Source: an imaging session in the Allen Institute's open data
# An hour of 8 Hz flicker in mouse visual cortex: neurons keep the beat, and for a time the population halves it

A light flashed eight times a second for an hour while a mouse ran on a disc. About half of the neurons recorded in its primary visual cortex followed the flashes. Each had its own moment in the cycle, so their responses largely cancelled in the population average. Then, about two minutes in, the population took up a rhythm that the light did not contain. It rose and fell four times a second, favouring every other flash, and every second or two it switched between the odd flashes and the even ones. This half-rate rhythm was strong for about a quarter of an hour and then faded. The overall response to the flashes never wore out, although individual cells gained or lost strength, and by the end it came 13 ms later.

A steady stimulus therefore did not produce a steady cortex. All measurements below come from one session in one mouse. Results from other work and guesses about mechanism are marked as such.

## The circuit and the experiment

Signals from the retina reach primary visual cortex (V1) through the thalamus. They arrive most strongly in layer 4 and pass upward to layers 2 and 3. Local inhibition limits the response at each step, and the cortex projects back to the thalamus, closing a loop that can oscillate. Rhythmic light is a way to ask how faithfully this circuit passes on timing. Hour-long flicker, mostly at 40 Hz, is also being tested as a way to impose a chosen rhythm on the brain.

The mouse was an eight-month-old female whose neurons, excitatory and inhibitory alike, made the fast calcium indicator jGCaMP8s, confined largely to cell bodies. A two-photon microscope recorded a column of V1 400 µm wide. Seven planes, from 95 to 334 µm deep, yielded 2,415 neurons. These depths span layers 2/3 and probably reach the top of layer 4. An eighth, shallower plane held almost no cellular signal. The head-fixed mouse had no task and ran during 85% of the flicker hour.

The session is labelled "8hz", but its stimulus log does not mention flicker. The evidence is stray light that reached the microscope's detector. It began ten minutes into the recording, switched on for 62.5 ms and off for 62.5 ms, and stopped an hour later, leaving six and a half minutes of recovery. I take this to be a lamp the mouse could see; its colour, brightness and position are unknown. The stray light gave the timing of the flashes to better than a millisecond and was subtracted from the neurons' signals. Each neuron was sampled only 9.5 times a second, but the samples fell at different points in 28,800 cycles, which reveals its average response in fine detail.

The log does list films throughout the session, including an 81-second sequence repeated 20 times during the flicker. The neurons ignored that sequence: 0.6% responded repeatably, where chance gives 1%. The screen may have been hidden, or the flicker may have overwhelmed it. The periods before and after are thus free of flicker, but not known to be dark.

## Half of the neurons follow, each at its own moment

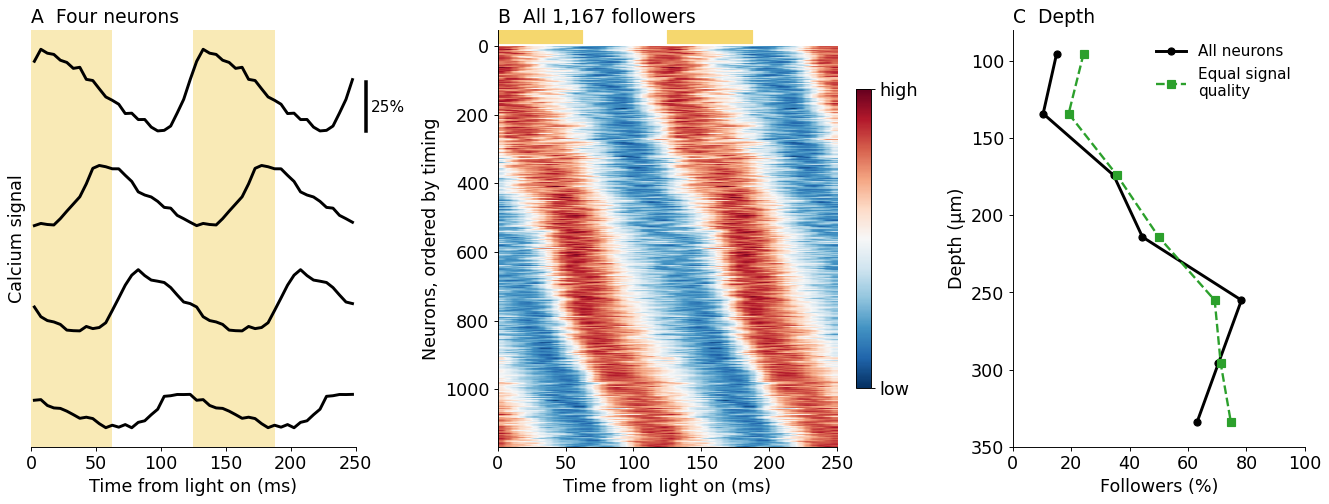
Of the 2,415 neurons, 1,167 (48%) carried a reliable 8 Hz ripple. I call these followers. Before and after the flicker, 0.1% of neurons showed such a ripple, which is the chance rate. The typical follower's ripple was small, roughly 7% of its resting fluorescence from trough to peak. A minority did most of the work: the strongest tenth of all neurons held 74% of the power at 8 Hz.

In strong followers, calcium rose for about 41 ms and decayed for the remaining 84 ms (panel A; yellow marks light on). This is the sawtooth expected when spikes fall in one short window per cycle. It does not mean that a cell fired on every flash. Neurons rarely answered both the onset and the offset of the light equally: only 15 had a reliable 16 Hz component larger than their 8 Hz one.

The preferred moments covered the whole cycle (panel B). Its four quarters held 26%, 26%, 28% and 20% of the followers. Each cell's timing was its own, agreeing to a median of 3 ms between interleaved halves of the hour. The 124 strongest followers were less scattered, with 72% rising fastest between 38 and 75 ms after the light came on. Even so, adding all the followers together left only 14% of the amplitude they would have produced in unison.

Timing formed no map. Followers 15 to 30 µm apart differed by 31 ms on average, those more than 200 µm apart by 30 ms, and random pairs would differ by 31 ms. Cells stacked above one another were no more alike. Only touching neighbours were slightly closer, at 28 ms, and shared light could explain that.

The stray light was about three times the size of a typical ripple, but its remains cannot produce this pattern, because it is square in shape and has the same timing in every cell. Only about 2% of patches in the empty plane showed a ripple. The likely source of the diversity is that each neuron receives its own mixture of inputs signalling brightening and darkening, with different delays. In a repeating cycle, however, a late response to light cannot be told from an early response to dark.

## Following weakens toward the surface

Followers made up 10 to 15% of neurons in the two shallowest planes, 35 to 44% at 174 and 214 µm, and 63 to 78% in the three deepest planes (panel C above). The shallow planes were dimmer, which hides small responses and exaggerates this gradient. The difference nevertheless remained among neurons of similar signal quality: 38% followed in the upper four planes and 72% in the lower three. The apparent peak at 255 µm disappeared in that comparison.

This agrees with electrical recordings in mice, in which locking to flicker weakens from thalamus to layer 4 and again to layers 2/3, most clearly at 40 Hz (Schneider and colleagues, Cell Reports, 2023). Those authors attribute the loss to neurons smoothing their inputs over time. The present session suggests that the loss is already substantial at 8 Hz. Scattered timing could add to it, because a cell that pools inputs peaking at different moments receives a nearly steady drive.

## The population favours every other flash

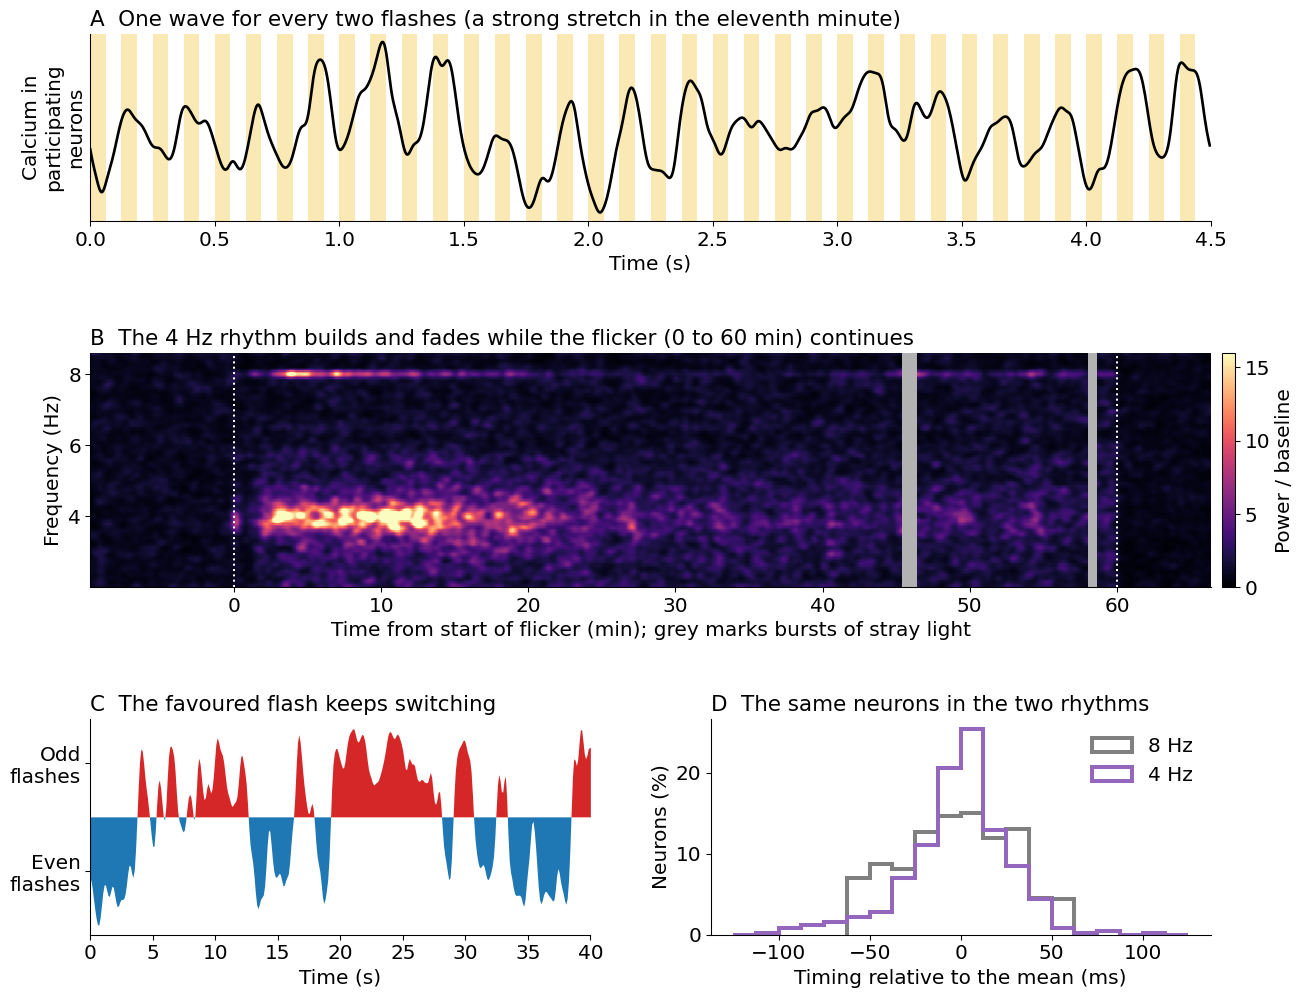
The 4 Hz rhythm first appeared as three bouts, each one to two and a half seconds long, within 13 seconds of the first flash. It then vanished for about a minute before returning in force (panels A and B). From minute 3 to minute 15, power near 4 Hz in the population average was about 12 times its level before the flicker. It fell to five times that level in minutes 15 to 30, and to three times late in the hour, when little distinct peak remained. It was absent once the light stopped.

The rhythm was tied to the flashes, but it had two equivalent ways to align with them. It favoured odd flashes about half of the time and even flashes the other half. It typically held one choice for 1 to 1.5 seconds, and at most about 9 seconds, switching roughly 400 times in twelve minutes (panel C). The whole column switched together. Upper and lower neurons agreed on the favoured flash 92% of the time, and opposite sides of the field agreed 91% of the time. Without flicker, the same comparisons gave 54%.

At least 26% of all neurons took part, including 45% of the followers and 9% of the rest. Among 505 neurons carrying both rhythms, 96% peaked in the same half of the 4 Hz cycle, so nearly all favoured the same flash. They were only modestly closer in time: 80% peaked within one 62 ms window in the slow rhythm, against 68% in the fast one (panel D). But a given scatter fills only half as much of a cycle twice as long. Their summed response therefore kept 81% of its in-unison amplitude at 4 Hz, against 19% at 8 Hz. The slow rhythm behaves like a shared gate, opening and closing on cells that still keep separate times.

The lamp did not alternate: the empty plane showed no trace of the rhythm. Footfalls are also an unlikely cause. The rhythm kept its frequency at different running speeds and was missing when the mouse ran before the flicker. Its link to 4 Hz fluctuations in wheel speed was consistent but slight, about 1% of its variance. The wheel also carried a tiny 8 Hz ripple, about 0.1 cm/s at first, which faded over the first half hour. That may be a small motor response to the flashes, or interference from the lamp.

Other work shows that flicker can evoke responses at fractions of its own frequency in human EEG, and that a model of interacting excitatory and inhibitory populations reproduces them (Labecki and colleagues, Frontiers in Computational Neuroscience, 2016). Mouse V1 also has a 3 to 5 Hz rhythm of its own, which has been linked to the loop with the thalamus (Nestvogel and McCormick, Neuron, 2022).

My guess is that the flicker captured an oscillator of this kind. A circuit that needs a little over 250 ms to recover from one wave would miss the next flash and catch the one after. It should also occasionally fall behind, and it did: in 81% of switches the rhythm slipped later rather than earlier. The three opening bouts ran at 3.7 to 3.9 Hz, also slightly slower than half the flash rate.

One fact counts against the guess. The native rhythm belongs to still animals and vanishes when they move (Senzai and colleagues, Neuron, 2019). This mouse was running for 94% of the period when its rhythm was strongest, and fast running then nearly tripled the rhythm's power. Only in the second half hour was the weakened rhythm larger at rest. The recording cannot locate the oscillator, and an origin in the retina remains possible.

## The overall response holds its strength but arrives later

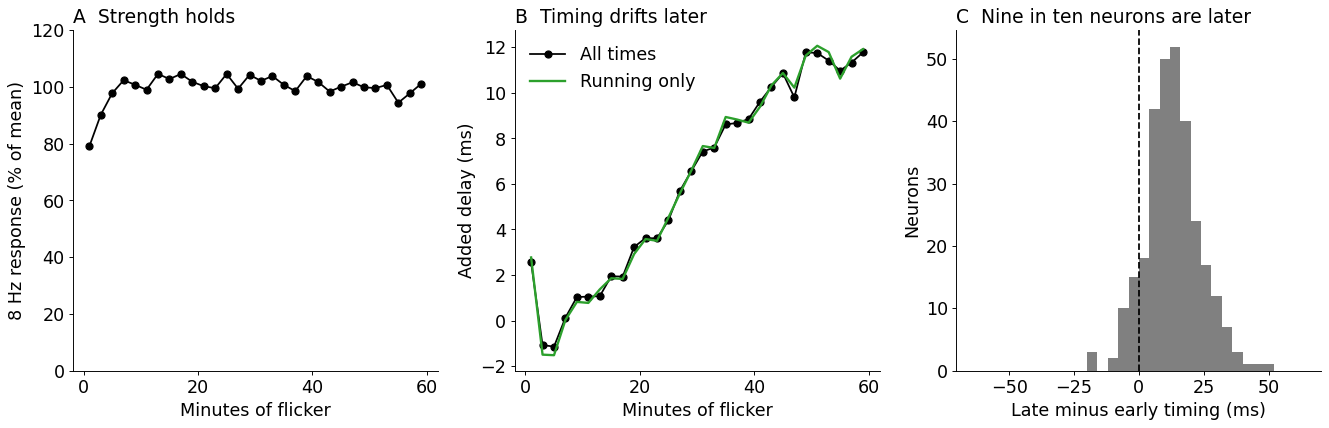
Thousands of repetitions did not weaken the 8 Hz response, measured in each neuron and then pooled. It began at 79% of its hour-long average, reached full strength in about six minutes, and stayed within about 6% of that level (panel A). The 8 Hz line in the population average, in the previous figure, nonetheless faded in mid-session. The cells were cancelling one another more completely, so an average alone would have falsely suggested fatigue.

The steady total hid a changing cast. Among about 400 strong followers, 16% lost more than half of their ripple between minutes 2 to 12 and the last ten minutes, and 18% more than doubled it. Noise alone produced such changes in 1%. The most excited cells also changed, fastest at the start. Of the tenth of neurons most excited in the first minute, only 39% were still in that group five minutes later. Across the same interval at the end of the hour, 70% stayed. A slow shift of focus is an unlikely cause, since the planes drifted by less than 1 µm over the session.

Timing advanced by about 4 ms in the first few minutes, then drifted later until about minute 50 (panels B and C). Among 298 neurons that followed clearly both in minutes 2 to 12 and in the last ten minutes, 90% were later at the end. The median delay was 13 ms, a tenth of the cycle, and the middle half of cells shifted by 7 to 19 ms. The median was 12 to 17 ms in every plane from 174 µm down. The lamp's own timing varied by only about 0.2 ms. The delay persisted at matched running speeds, and it kept growing after the 4 Hz rhythm had faded.

A delay shared across depths could be inherited from earlier in the pathway. One candidate is slow adaptation in the retina. In bright light, mouse rods first lose sensitivity and then gradually recover it (Tikidji-Hamburyan and colleagues, Nature Communications, 2017), and a growing contribution from these slow receptors could retard the response. This is a guess, and the session cannot separate an hour of flicker from an hour in the apparatus. Changes in pupil size, thalamic state or the cells' calcium handling could also contribute, and the stray light itself grew about 8% stronger over the hour.

## Flicker redistributes activity more than it adds to it

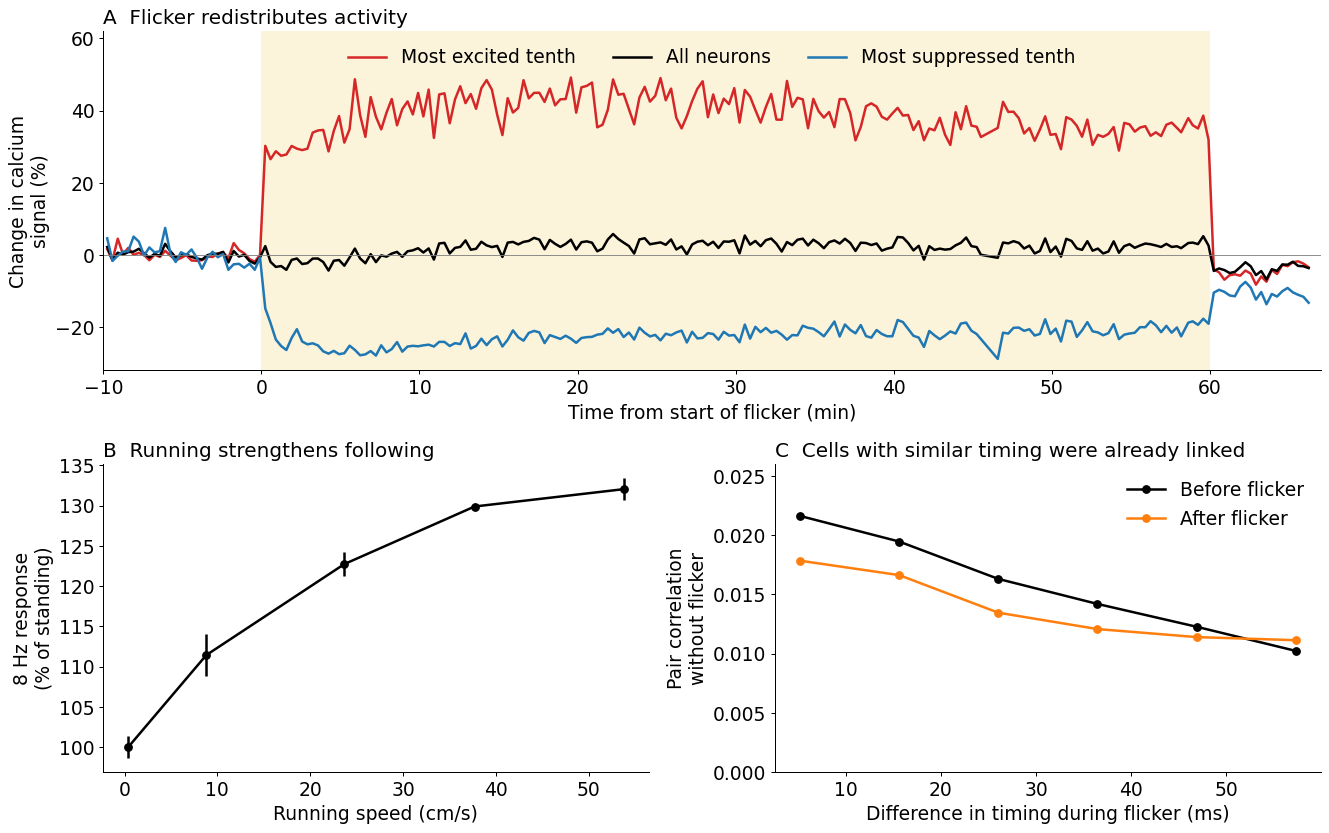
Averaged over all neurons and the whole hour, the calcium signal rose by only a few percent. That figure hides large opposing changes (panel A). The most excited tenth of neurons rose by roughly 40% and the most suppressed tenth fell by roughly 20%, sizes that depend on how resting brightness is estimated. Both groups stayed displaced for the full hour. When the light stopped, the excited cells dropped back at once, while the suppressed cells recovered only about halfway.

Comparing only periods of running, 20% of neurons were reliably raised by more than a tenth during the first ten minutes, and 25% were lowered by as much. Only 0.5% changed that much between the two halves of the baseline. By the last ten minutes the balance had tipped toward excitation, with 27% above the baseline and 15% below it. Relative to the recovery period the shares were 33% and 10%, because the population sat about 4% below its original baseline after the light stopped. About half of that drop was background drift, also seen in the empty plane.

Followers were raised more often than other neurons, 32% against 8% in the first ten minutes. Keeping time did not require being excited, however, since 22% of followers were lowered in that period. The early balance also varied with depth. In the deepest plane only 8% of neurons were raised and 46% were lowered, whereas at 255 µm 33% were raised and 17% lowered. One possible mechanism is that strongly driven cells recruit inhibition that holds down their neighbours, and that this inhibition is itself rhythmic. Inhibitory cells were not separately labelled here, so that could not be tested.

## Running changes the size of the response, not its timing

The 8 Hz response grew with running speed (panel B above). Relative to standing, it was 11% larger at a slow walk, 23% larger near 24 cm/s and 32% larger above 45 cm/s. Its timing differed by less than 1 ms across these speeds. Locomotion and elapsed time therefore acted on different properties of the pooled response: running changed strength, while the passing hour changed delay.

The effect of running also depended on the stimulus. Before the flicker, 10% of neurons became more active with speed and 19% less active. In the last twenty minutes of flicker, about 35% became more active with speed. Afterwards the share returned to 10%. This fits a circuit in which locomotion amplifies visual input that is already present, and it resembles the known difference between running in darkness and running during visual stimulation (Pakan and colleagues, eLife, 2016). Without pupil measurements, movement cannot be separated from the arousal that accompanies it.

## Cells that share a moment were already weakly linked

Neurons that would adopt similar timing already fluctuated together slightly more before the first flash (panel C above). Among 544 strong followers, pairs that later peaked within 16 ms of each other had a baseline correlation of 0.021. Pairs that later peaked at nearly opposite times had a correlation of 0.011. Both values are small, partly because single-cell signals were noisy, and timing explained less than 1% of the variation among pairs. The difference nevertheless lay far outside the shuffled range. It held for cells more than 30 µm apart and survived allowance for running and for population-wide fluctuations. Such cells may share inputs or connect to one another, although a common response to something visible during the baseline is not excluded.

An hour of activation at the same moment might be expected to strengthen those links. There was no sign that it did. Afterwards, similarly timed pairs correlated at 0.018 and oppositely timed pairs at 0.011. Nor did the circuit carry on the beat: the 8 Hz pattern was gone within about a second of the last flash. The recovery period was short and the mouse ran less during it, so slower or subtler plasticity could have been missed.

In this mouse, the flicker timed half of the neurons without making them act in unison. The rhythm in which their responses added up best was at half the frequency of the light, and it was strong only in the early part of the hour.

